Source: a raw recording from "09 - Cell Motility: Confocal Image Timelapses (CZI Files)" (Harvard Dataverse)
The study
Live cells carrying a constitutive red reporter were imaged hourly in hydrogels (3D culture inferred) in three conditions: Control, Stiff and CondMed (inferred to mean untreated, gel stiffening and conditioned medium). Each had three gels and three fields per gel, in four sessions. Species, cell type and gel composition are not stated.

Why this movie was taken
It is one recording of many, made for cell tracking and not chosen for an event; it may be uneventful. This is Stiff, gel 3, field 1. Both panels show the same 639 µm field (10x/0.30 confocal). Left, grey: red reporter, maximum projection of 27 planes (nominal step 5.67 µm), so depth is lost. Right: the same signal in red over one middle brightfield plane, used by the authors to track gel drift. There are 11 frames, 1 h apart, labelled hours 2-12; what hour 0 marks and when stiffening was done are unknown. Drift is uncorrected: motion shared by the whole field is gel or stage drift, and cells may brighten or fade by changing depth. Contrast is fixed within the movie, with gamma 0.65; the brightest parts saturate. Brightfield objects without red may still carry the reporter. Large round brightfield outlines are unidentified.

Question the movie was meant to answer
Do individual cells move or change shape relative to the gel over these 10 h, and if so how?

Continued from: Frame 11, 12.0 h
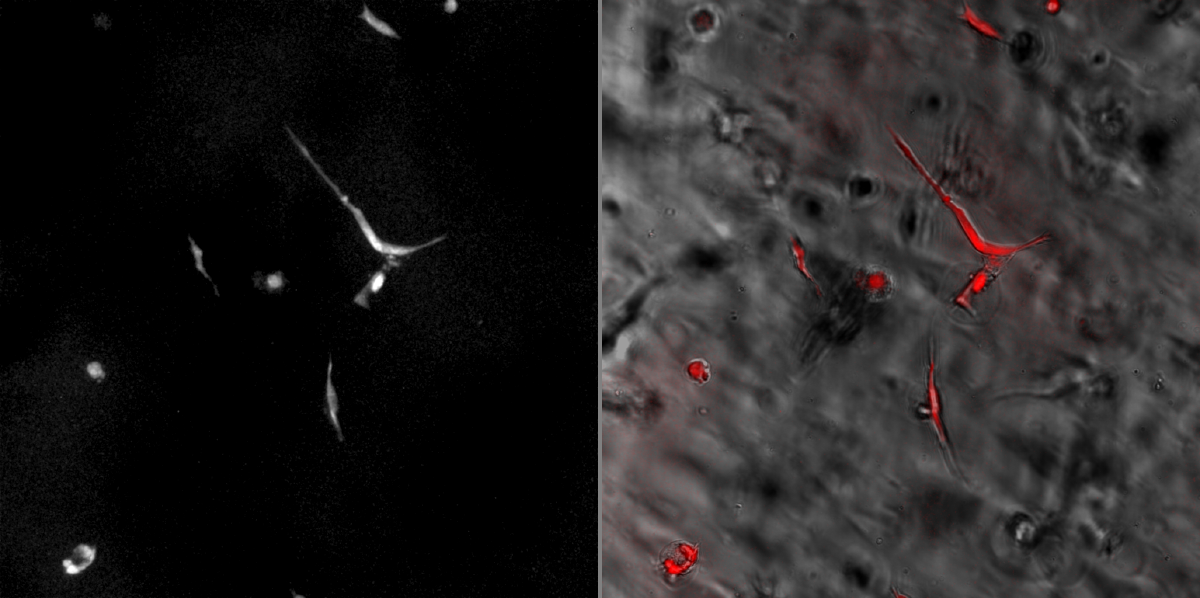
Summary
A few reporter-carrying cells sit in the gel as two stable forms: elongated cells and compact round cells. In other 3D cultures, elongated cells grip the matrix through integrins and pull with actomyosin (PMC3857815); anchorage here is inferred from tips that held. From 2 to 12 h the cells were displaced about 27 µm together with brightfield landmarks in the gel, which is drift.

The clearest change is in the blunt lobe beside the spread cell. Its reporter gathered step by step toward that cell, from a lobe about 32 µm long at 2 h, through two distinct parts at 5 h, to a bright oval of about 18-19 µm at 11-12 h, while its forked far end held. The spread cell's side branch kept about the same reach but filled with reporter, mainly from 7 to 11 h. Its long process shortened by about 6 µm at 10 h and regained its reach at 11-12 h. The central spindle's lower process also gained reporter, and the left spindle's upper end thinned at 8 h, while both bodies stayed put. In the lower lumpy cell, two reporter masses became joined along one rim from 7 h and formed an open arc by 11-12 h. No round cell spread, and no division was recognised.

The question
The movie answers partly. Relative to the gel, spindle and round cells moved no more than a few micrometres in ten hours, within measurement error and slight unevenness of the drift. The bright parts of the blunt lobe and of the lumpy cell shifted about 5-8 µm, through change of shape rather than travel. Cells did change shape, by moving cytoplasm within outlines that were already there: gathering in the lobe, filling in thin processes, and redistribution inside the lumpy cell. Only the long process's tip clearly shortened and re-extended. Hourly projections cannot separate small protrusion from tilt or cytoplasm flow, nor show movement in depth, and shared changes of brightness (a rise to 9 h, dips at 10 and 12 h) make the faintest tips unreliable. Two control fields filmed over the same hours also show cells staying within about 5 µm, so this stillness is not peculiar to the stiff gel; so few cells cannot show whether stiffening has a smaller effect.

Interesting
1. The blunt lobe's reporter became a compact bright mass beside the spread cell, while fine strands still joined the two and the far end held. This could be cytoplasm moving within one cell, or a neighbour contracting, rounding up for division or preparing to detach. My confidence is high for the change and low for the cause. Nuclear and membrane labels, photobleaching across the strands and longer imaging would tell.

2. The lower lumpy cell's outline is about 45 µm wide, twice that of the other round cells, and much of it lacks reporter. It could be one cell with large vacuoles, a cluster in which only some cells are labelled, or a slowly failing cell. The joining of its two masses into an arc is fairly certain, its cause is not. Membrane, nuclear and viability dyes with finer depth steps would test it.

3. The central spindle's brightfield line continues tens of micrometres beyond its lower reporter end, still at 12 h, although reporter became stronger farther down it. It could be a very thin process being filled or a channel left in the gel by earlier retraction. I am confident of the mismatch, but not of the explanation. A membrane dye with a fluorescently labelled gel would distinguish them.

